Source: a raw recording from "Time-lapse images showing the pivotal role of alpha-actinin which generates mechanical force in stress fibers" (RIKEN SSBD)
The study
The authors use mouse C2C12 myoblasts expressing either an shRNA against all four isoforms of the actin crosslinker alpha-actinin or a non-targeting shRNA. The archive holds confocal time-lapses of stress fibers, FRAP of GFP-actin on a stress fiber, and phase-contrast migration movies of sparse cells on fibronectin-coated glass or 2.3 kPa polyacrylamide gel.

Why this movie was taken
It is one of several single-cell migration recordings, collected so that control and knockdown cells can be compared on each substrate. This one is a non-targeting control on glass, seeded sparsely and grown overnight. Grey is phase contrast (Nikon BioStation IM, 37 C, 5% CO2), with no fluorescence. One panel, 25 frames, 10 min apart, 0 to 240 min; 0.441 µm per pixel, field 353 x 265 µm. No stimulus or drug is recorded. Of 7 focal planes 2 µm apart, the sharpest overall is shown throughout, so parts of the cell may be out of focus. Contrast is fixed, bright halos can clip, and drift is uncorrected. Stationary blurred rings or shading, and any whole-field brightness change, are probably instrumental or out-of-focus material (inferred).

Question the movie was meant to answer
How do the shape and position of a control myoblast on glass behave over 4 hours, for comparison with the other conditions?

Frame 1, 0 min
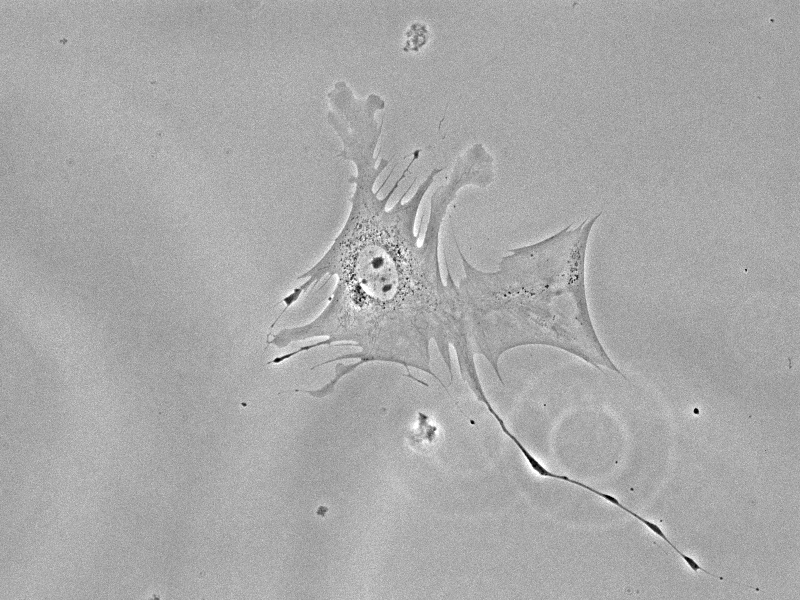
This single C2C12 myoblast is spread thin on fibronectin-coated glass, its shape set by a balance between outward actin polymerisation and inward actomyosin pull. In adherent cells generally, branched actin pushes out lamellipodia, integrin adhesions anchor them, and contractile stress fibers, crosslinked by alpha-actinin, pull on those anchors; net movement requires some adhesions to release while others hold. This non-targeting control retains alpha-actinin, so it gives the baseline for how shape and position change on a stiff substrate.

The cell is multipolar, with no single front. Two arms next to the nucleus end in broadened, ruffled tips, probably active lamellipodia. Across a narrower waist, a large fan-shaped lobe has smooth concave edges strung between pointed corners, as expected of an edge under tension between fixed adhesions. Only one nucleus is visible, with dark nucleoli and a surround of granules (probably vesicles and mitochondria), so I read the lobe as part of the same cell.

Slender fibers between the arms and along the margin suggest earlier retraction. A beaded tail roughly 145 µm long is probably a trailing process left by past movement, its swellings perhaps cytoplasm gathered along a thinning strand. One frame cannot show which protrusions are advancing.

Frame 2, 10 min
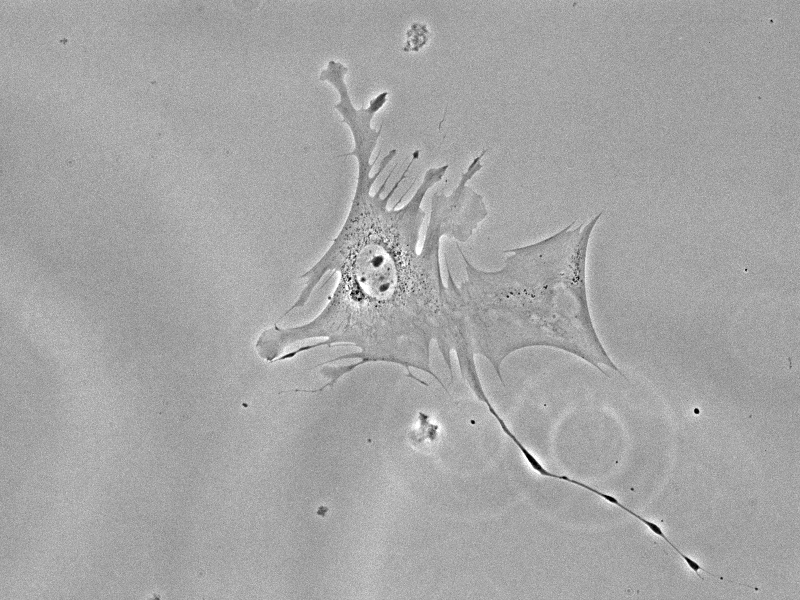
The myoblast is remodelling its edge without moving its body: protrusions turn over within 10 minutes while the nucleus and the large lobe stay almost in place. The longer arm beside the nucleus pushes its tip about 10 µm farther, roughly 1 µm/min on average, yet its broad end narrows and its side branch condenses into a dark, thick spindle. The neighbouring arm loses its distal lamella, leaving a tapered strand, while a new thin, ruffled sheet spreads from its flank toward the lobe. On the opposite side of the nucleus, a pointed process opens into a rounded lamellipodium.

Actin assembly is probably shifting to new sites as older sheets lose adhesion and actomyosin gathers their cytoplasm into thicker remnants. The earlier reading of active arm tips holds, but they are short-lived. The lobe's corners and the beaded tail barely change, suggesting that firm adhesions there help hold the cell while competing protrusions pull in different directions.

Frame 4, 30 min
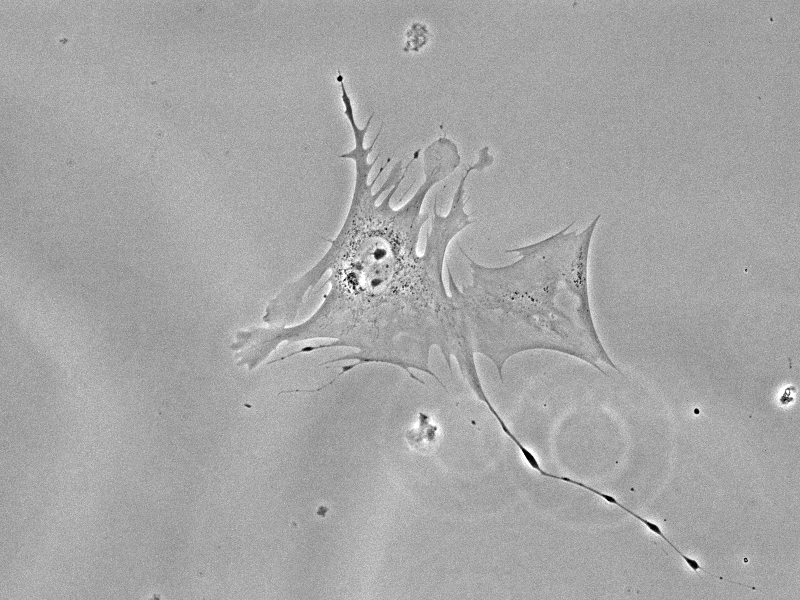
The myoblast is redistributing its protrusions, with growth now strongest on the side of the nucleus away from the lobe. There the rounded lamellipodium advances about 10 µm, mostly in the first 10 minutes, before its edge splits into fingers, while a narrow process beside it broadens into a lamella. The longest arm extends further until 20 min, then loses its flat tip and shortens by more than 10 µm to a dark, beaded strand. That delay suggests actin pushing outlasted firm adhesion, and contraction then gathered the poorly anchored tip. The flank sheet facing the lobe has also collapsed into a knob and then spikes, while a short process between the arms opens into a new lamella.

The nucleus barely translates, but its nucleoli swing about 20°, perhaps reflecting rotation or deformation as forces shift, though focus may contribute. The lobe and tail remain almost fixed, supporting firm anchorage there; new protrusion has not yet produced net migration.

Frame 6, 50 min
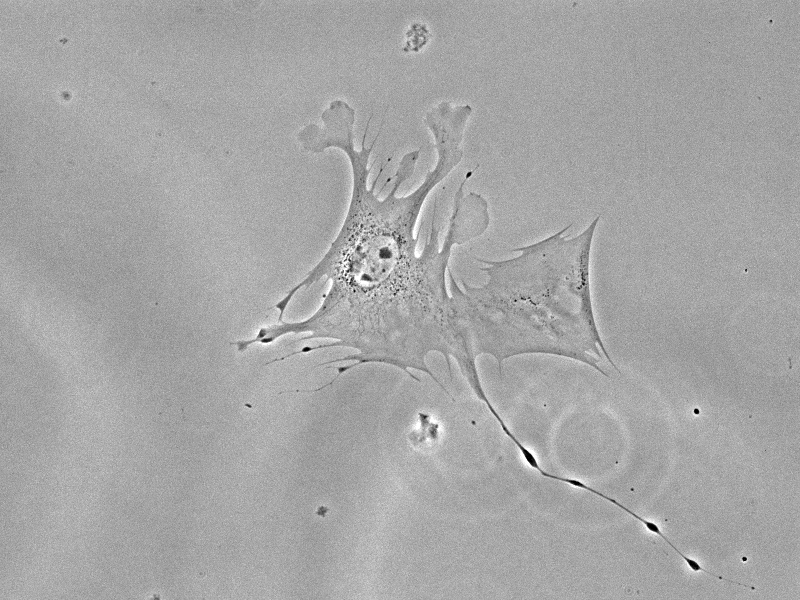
The myoblast shifts its protrusive effort back to the arms beside the nucleus, while the opposite side withdraws. The longest arm's beaded strand, already losing its hold, collapses by 40 min, and a broad lamellipodium opens sideways near its base, splitting into two lobes by 50 min. The middle arm advances its lamella about 15 µm, and the third condenses to a dark knob before a rounded sheet grows from its flank. Across the nucleus, the two lamellae that had led growth shrink to thickened strands, though one thin tip still reaches its former position. Actin assembly probably restarts beside failed sites, where adhesion remains.

The nucleoli keep turning the same way, by about another 30°, and the oval nucleus tilts with them, making true nuclear rotation more likely. The lobe and tail tip hold fast, but one tail swelling appears about 15 µm nearer the body, suggesting mobile cytoplasm within an anchored strand. Net migration remains negligible.

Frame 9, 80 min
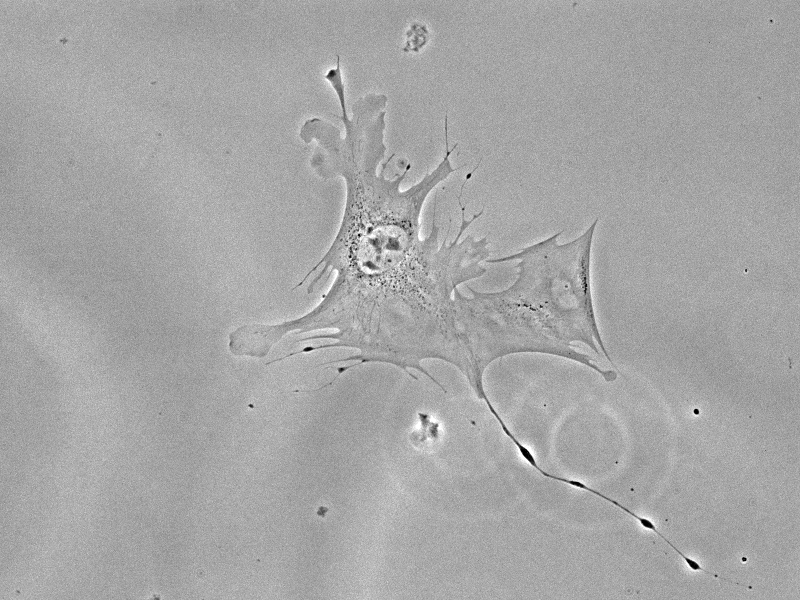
The myoblast keeps replacing lamellipodia locally, and the longest arm now has the strongest outward push. That arm's tip advances about 24 µm by 70 min, then collapses by 80 min into a dark spindle with a thin distal strand. Meanwhile a neighbouring lamella advances and a side sheet opens, so actin assembly probably shifts within the arm. The middle arm loses its lamella sooner: by 60 min it has gathered into thick, haloed knobs, then leaves a tapered stump with fine fibers, as expected if adhesions fail under contraction.

Across the nucleus, the withdrawn arm thins further, then respreads by 80 min into a rounded lamellipodium at its former tip, supporting regrowth from retained adhesions. Sheets from the third arm and lobe spread into the cleft between them, and the lobe corner near the tail grows a small rounded tip, so anchored corners can still protrude.

The nucleus moves about 6 µm toward the arms, while its rotation slows to roughly 10°. A diffuse grey mass now lies across it and shifts relative to the nucleoli, which keep their spacing, so it is probably cytoplasmic material above or below the nucleus. It may be the dark granular clump that sat against the nucleus until 40 min. The anchored lobe and tail still limit net migration.

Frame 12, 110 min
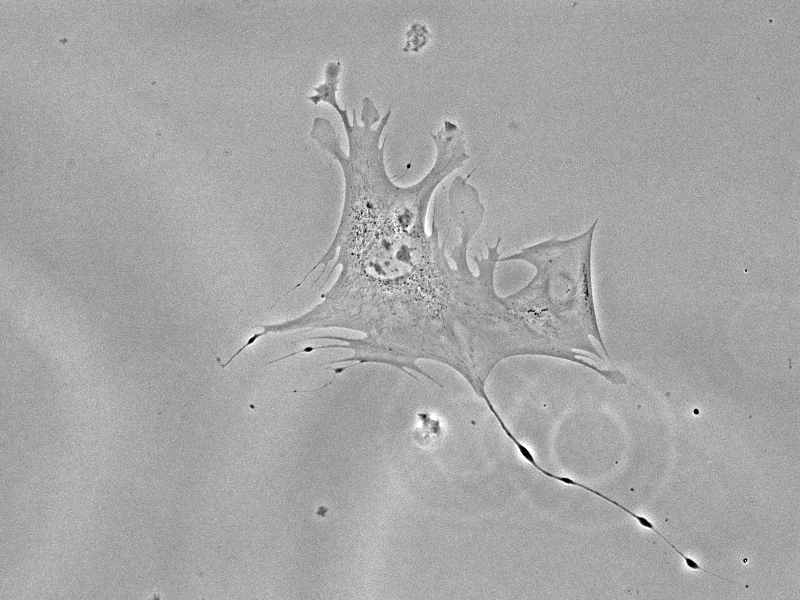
The myoblast again spends its protrusive effort on renewing its edge rather than moving, and it often regrows over ground it recently gave up. The longest arm's dark spindle is gone by 90 min; its base respreads, then sends a narrow, thickened tip back toward the old endpoint. The neighbouring arm's fibered stump reopens into a lamella that gains about 18 µm before its tip thickens. In the cleft, a sheet meets the lobe, leaving a ring of cell around bare substrate. A second sheet advances about 19 µm in the last 10 minutes along a retraction fiber, probably reusing retained adhesions. Across the nucleus, the rounded lamellipodium widens, then collapses into a spindle.

The grey mass finishes crossing the nucleus. It overlaps the largest nucleolus at 90 min, reaches the nuclear margin facing the arms at 100 min, and lies outside it by 110 min as a dark body in a clear halo. The nucleoli keep their spacing and turn together by about 15° more, so a piece pinched from the nucleus is unlikely; a vesicle cluster, an inclusion or attached debris fits better.

The nuclear outline also widens by about a quarter, probably by flattening, as in spreading fibroblasts whose nuclei flatten at constant volume (PMC8730821).

The nucleus's earlier shift toward the arms is not sustained. The rounded tip at the lobe corner creeps about 5 µm farther, while the rest of the lobe and the tail tip stay anchored.

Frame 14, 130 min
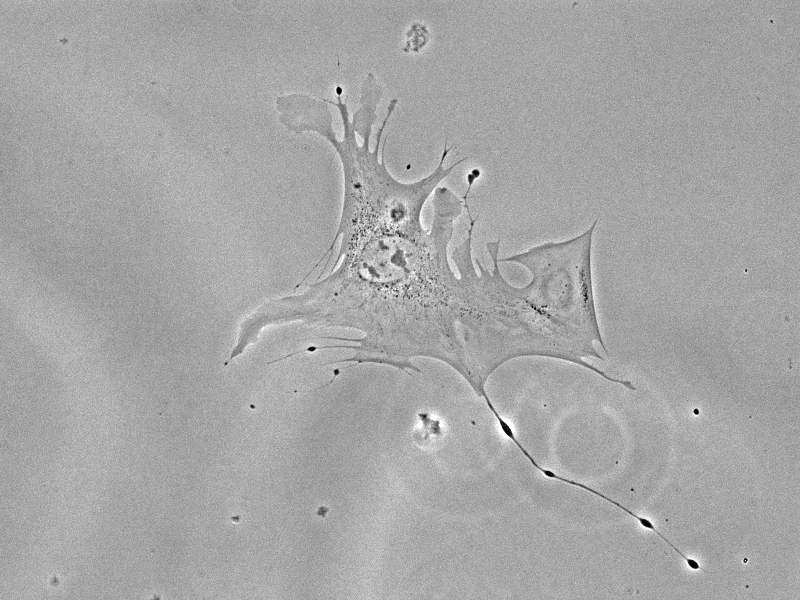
The myoblast shifts its spreading toward the side of the nucleus away from the lobe, again rebuilding protrusions along strands it had kept. There a sheet fills in behind the dark spindle by 120 min, then advances about 24 µm past it by 130 min, reaching nearly the old endpoint. Reuse of retained adhesions is the likely explanation.

The longest arm's tip collapses to a knob by 120 min while lamellipodia beside it grow 10-20 µm, and the middle arm loses its lamella, leaving spikes. The cleft sheet advances further until 120 min, then most of it retracts to beaded cytoplasm on a thin strand as a sheet spreads beside it, so poorly anchored growth still fails quickly. The small process at the lobe corner near the tail adds about 6 µm by 120 min, then narrows.

The two tail swellings nearest the body move about 14 and 9 µm toward it while the outer two stay put, suggesting cytoplasm is drawn in along an anchored strand.

Granules now lie between the small dark body and the nucleus's complete oval outline, so the two are separate, though the body's identity remains uncertain. The nucleoli turn no more than about 10° further, and net migration stays negligible.

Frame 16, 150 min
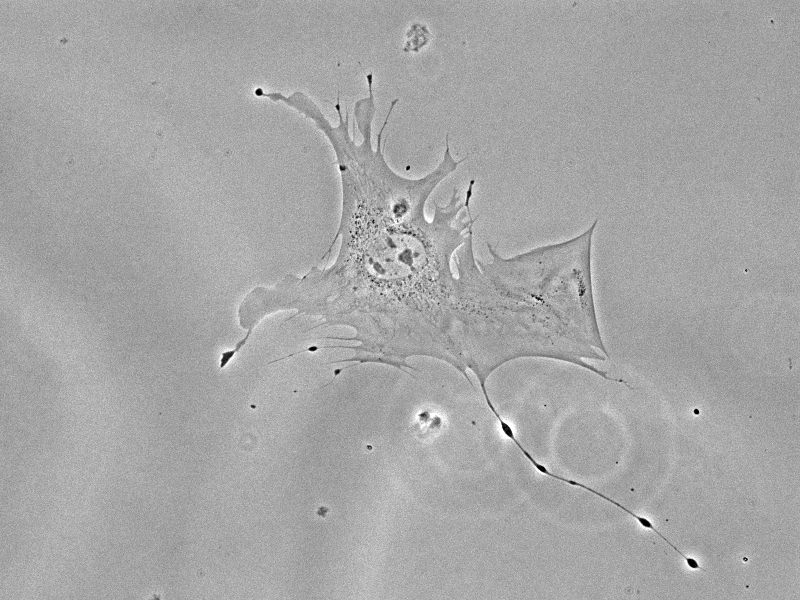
The myoblast repeats one protrusion cycle at several sites: a sheet thins behind its tip, the tip condenses, and new spreading restarts nearer the body. Across the nucleus from the lobe, the arm narrows to a neck by 140 min while its tip flares; by 150 min the tip is a dark spindle on a strand, and a broad lamellipodium has opened behind it. The longest arm's side sheet and its neighbour also narrow before their tips darken. Necks that thin while the tip holds suggest that contraction gathers cytoplasm before distal adhesions release.

In the cleft, the sheet widens at 140 min, then breaks into fingers. Where the lobe meets the cell body, however, the bare patch already ringed by cell shrinks to a sliver by 140 min and is closed by 150 min, probably because spreading inward from a continuous rim is better supported. The lobe corner's small process near the tail fails like the arms, thinning to a beaded fiber.

One tail swelling moves about 4 µm inward and a smaller one appears beyond it, consistent with mobile cytoplasm. The small dark body persists beside the nucleus, and a dark speck travels about 10 µm outward to the arm's edge, so material is carried away from the nucleus as well as toward it. Net migration remains negligible.

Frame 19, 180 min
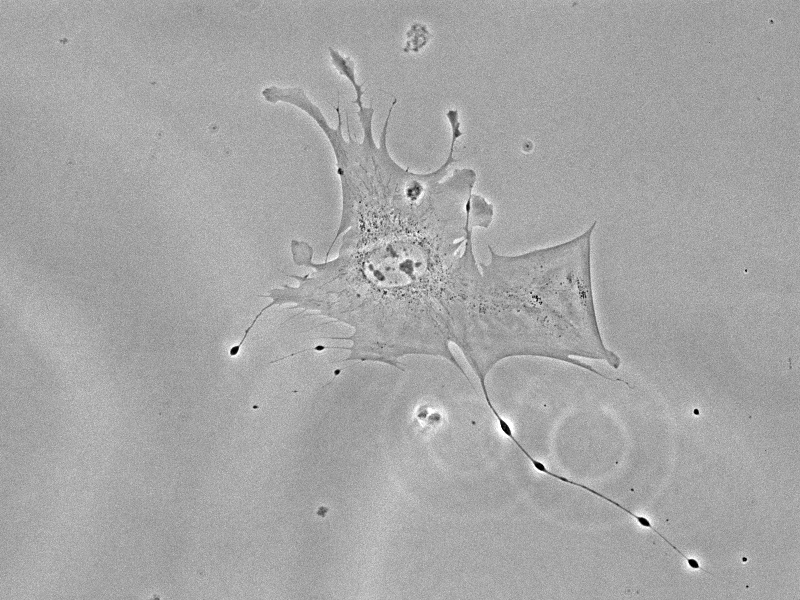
The myoblast keeps spending its actin on short-lived outgrowths, now weighted toward the arms and cleft while the opposite side empties. Two arm lamellae gain roughly 11-13 µm by 170 min. By 180 min one has darkened into a spindle, while the other's tip still moves ahead as its neck thins to a beaded strand, so contraction behind a sheet can overlap with pushing at its tip. The longest arm loses its knob and respreads to nearly the old endpoint.

In the cleft, fingers bridge to the thin strand and most gaps fill; a lamella then opens beyond it as its bead slides inward. The strand probably offers a ready-made anchor. Across the nucleus, the broad sheet collapses to a strand, and a small lamellipodium opens from a neighbouring spike.

The small dark body moves about 10 µm farther from the nucleus, which shifts about 4 µm the other way. Such independent movement suits an inclusion or attached debris. The lobe and outer tail stay anchored, but by 180 min the lobe corner near the tail opens a small rounded tip beside the fiber left by its earlier process.

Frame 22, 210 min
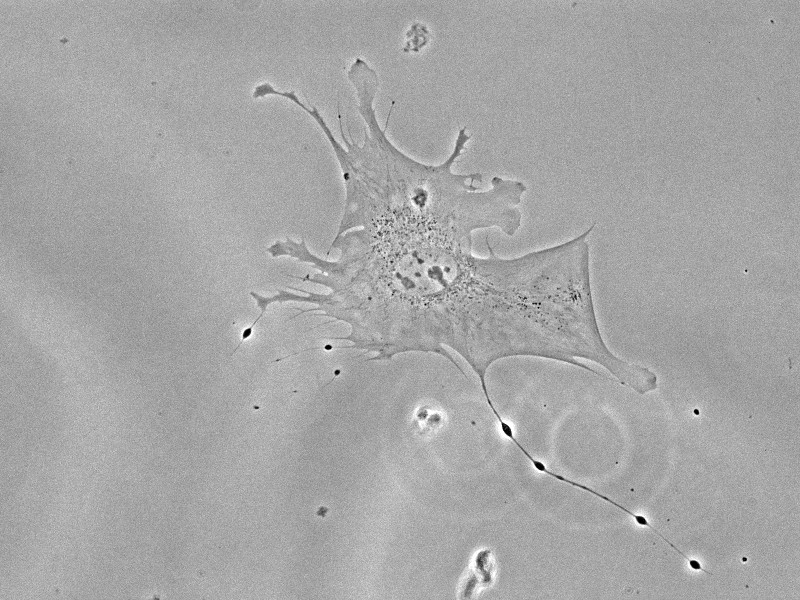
The myoblast now carries its nucleus toward the anchored lobe, its clearest directional movement so far. The nucleus advances 4-5 µm in each 10-minute step, about 13 µm in all, and the surrounding granules follow. The nucleoli keep their arrangement, so this is translation rather than rotation. As it starts, until 190 min, a bright, granule-poor band runs along the nucleus's trailing side between the bays on either side of the cell; it may be a tense actin bundle or thinned cytoplasm. Contractile or microtubule-motor forces acting on the nucleus have probably become unbalanced; unlabelled contrast cannot separate them.

The lobe corner nearest the tail extends steadily by about 18 µm beside the fiber left by its failed process and spreads into a rounded lamellipodium, without collapsing this time. In the cleft, the sheet absorbs its strand by 190 min and advances, then notches into two lobes.

Elsewhere turnover continues: the middle arm collapses by 190 min, then respreads; the longest arm thins to a strand; across the nucleus, a lamellipodium widens until 200 min, then condenses. The tail tip and the point of the lobe's other corner hold, so this is internal repositioning, possibly early polarization, rather than whole-cell migration.

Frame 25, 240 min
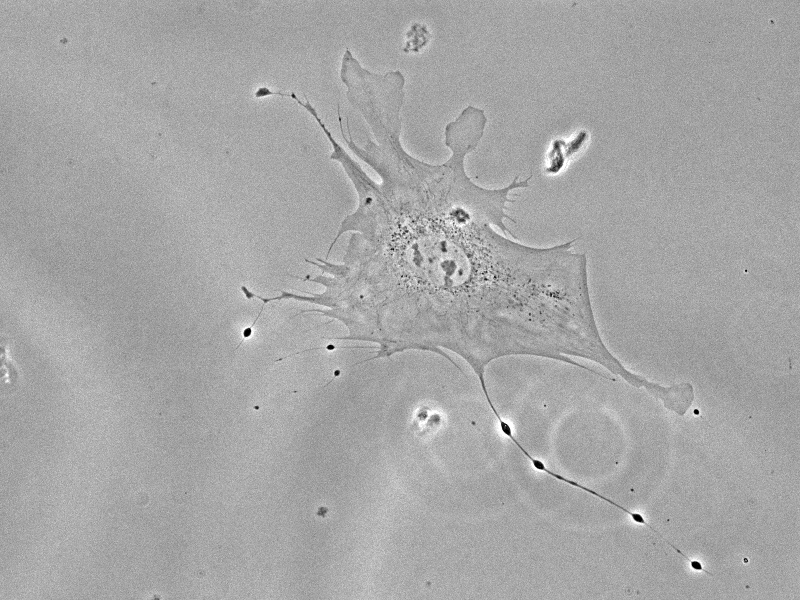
The myoblast keeps shifting its weight toward the lobe, and the nucleus now rotates as well as translates: it moves about 7 µm toward the lobe side while the nucleoli turn together by 35-40°. The forces on it probably include torque.

The lobe corner near the tail extends another 17 µm or so, at a steady 5-6 µm per 10 minutes, its neck narrowing behind the tip. The lobe's opposite corner gives way in steps: from 220 min the sheet frays and draws back, leaving a thin spike whose point holds until 230 min and then retracts about 10 µm, a first sign of anchorage failing there. The cleft sheet retracts to a fringe of spikes, but the bay behind it mostly fills, broadening the waist.

Across the nucleus, protrusions thin to spikes and strands, while the middle and third arms respread.

The small dark body moves 19 µm, alongside the nucleus, and the second speck moves about 14 µm inward from the arm edge. Both could be cargo or attached debris. Actin flow carries surface beads rearward on fibroblast lamellipodia (PMC5299216), but both had earlier travelled outward, so rearward flow alone does not explain their paths. The tail tip still holds, so after 4 hours the cell has repolarized somewhat without leaving its site.

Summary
This myoblast probably moves little because actin-driven protrusions compete around its edge while firm adhesions hold the rest against actomyosin pull. From 0 to 180 min, the arms and the side away from the lobe run a repeated cycle. A lamellipodium spreads, its neck thins, its tip condenses into a dark spindle or strand, and a new sheet opens nearby or over the same ground, often within 10-20 min. The body of the lobe and the tail tip stay nearly fixed; a small process at the lobe corner near the tail grows from 70 to 120 min, then collapses to a fiber. The nucleus shifts only about 9 µm net while its nucleoli turn roughly 65° by 80 min and 90° by 120 min. A dark body, probably an inclusion or attached debris, appears to cross over or under the nucleus between 50 and 110 min.

After 180 min the cell partly polarizes. The nucleus and its granules move about 20 µm toward the lobe by 240 min, and the lobe corner nearest the tail extends steadily by about 35 µm beside its old fiber. Bays between arms and lobe fill, turning the narrow waist into a broad sheet. The opposite corner frays from 220 min and its point retracts after 230 min, and protrusions across the nucleus thin to strands. The outermost tail swelling stays within about 2 µm.

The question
This control myoblast stays multipolar and changes its outline continually, but hardly leaves its site. The movie answers this clearly for one cell: 0, 50 and 110 min show protrusions replaced around an almost stationary nucleus, while 180 and 240 min show the late nuclear shift, extending lobe corner and filled waist. Net nuclear displacement is about 28 µm in 4 hours (roughly 7 µm/h), mostly after 180 min. Three cells in two other control recordings on glass moved their nuclei about 24-47 µm in the same time, so this cell lies toward the low end. Whether true migration follows is not shown. The comparison is answered only partly: so few control cells cannot reveal alpha-actinin's or stiffness's effect. Drift is negligible, since debris on the glass stays within about 0.5 µm.

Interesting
1. Tail swellings slide inward while the tip stays anchored: the two nearest the body move about 20-35 µm by 180 min, then stop, and the next creeps about 9 µm over the whole movie. This could be cytoplasm recovered along a strand, by transport or tension. Movement is fairly certain, mechanism not. Test: label membrane, microtubules and cytosol, then inhibit myosin II or dynein, or cut the strand.

2. The nucleus rotates early with little displacement, translates from 180 to 210 min, then turns 35-40° more while still moving. Nucleolar spacing stays nearly constant through the early turn, so rotation is likely. Its outline also widens by about half, from roughly 370 to 570 µm², mostly after 80 min. Flattening is the likely cause, as in spreading fibroblasts (PMC8730821), but growth before division is possible. Test: label DNA and microtubules, measure nuclear height and volume, and disrupt LINC complexes or dynein.

3. Arms collapse and regrow along retained strands. The lobe corner also failed once, yet its second attempt advances steadily for an hour. Adhesion stability may decide which protrusion lasts. Regrowth is clear; adhesion's role is a guess. Test: image paxillin and F-actin together, and compare lifetimes on patterned fibronectin.

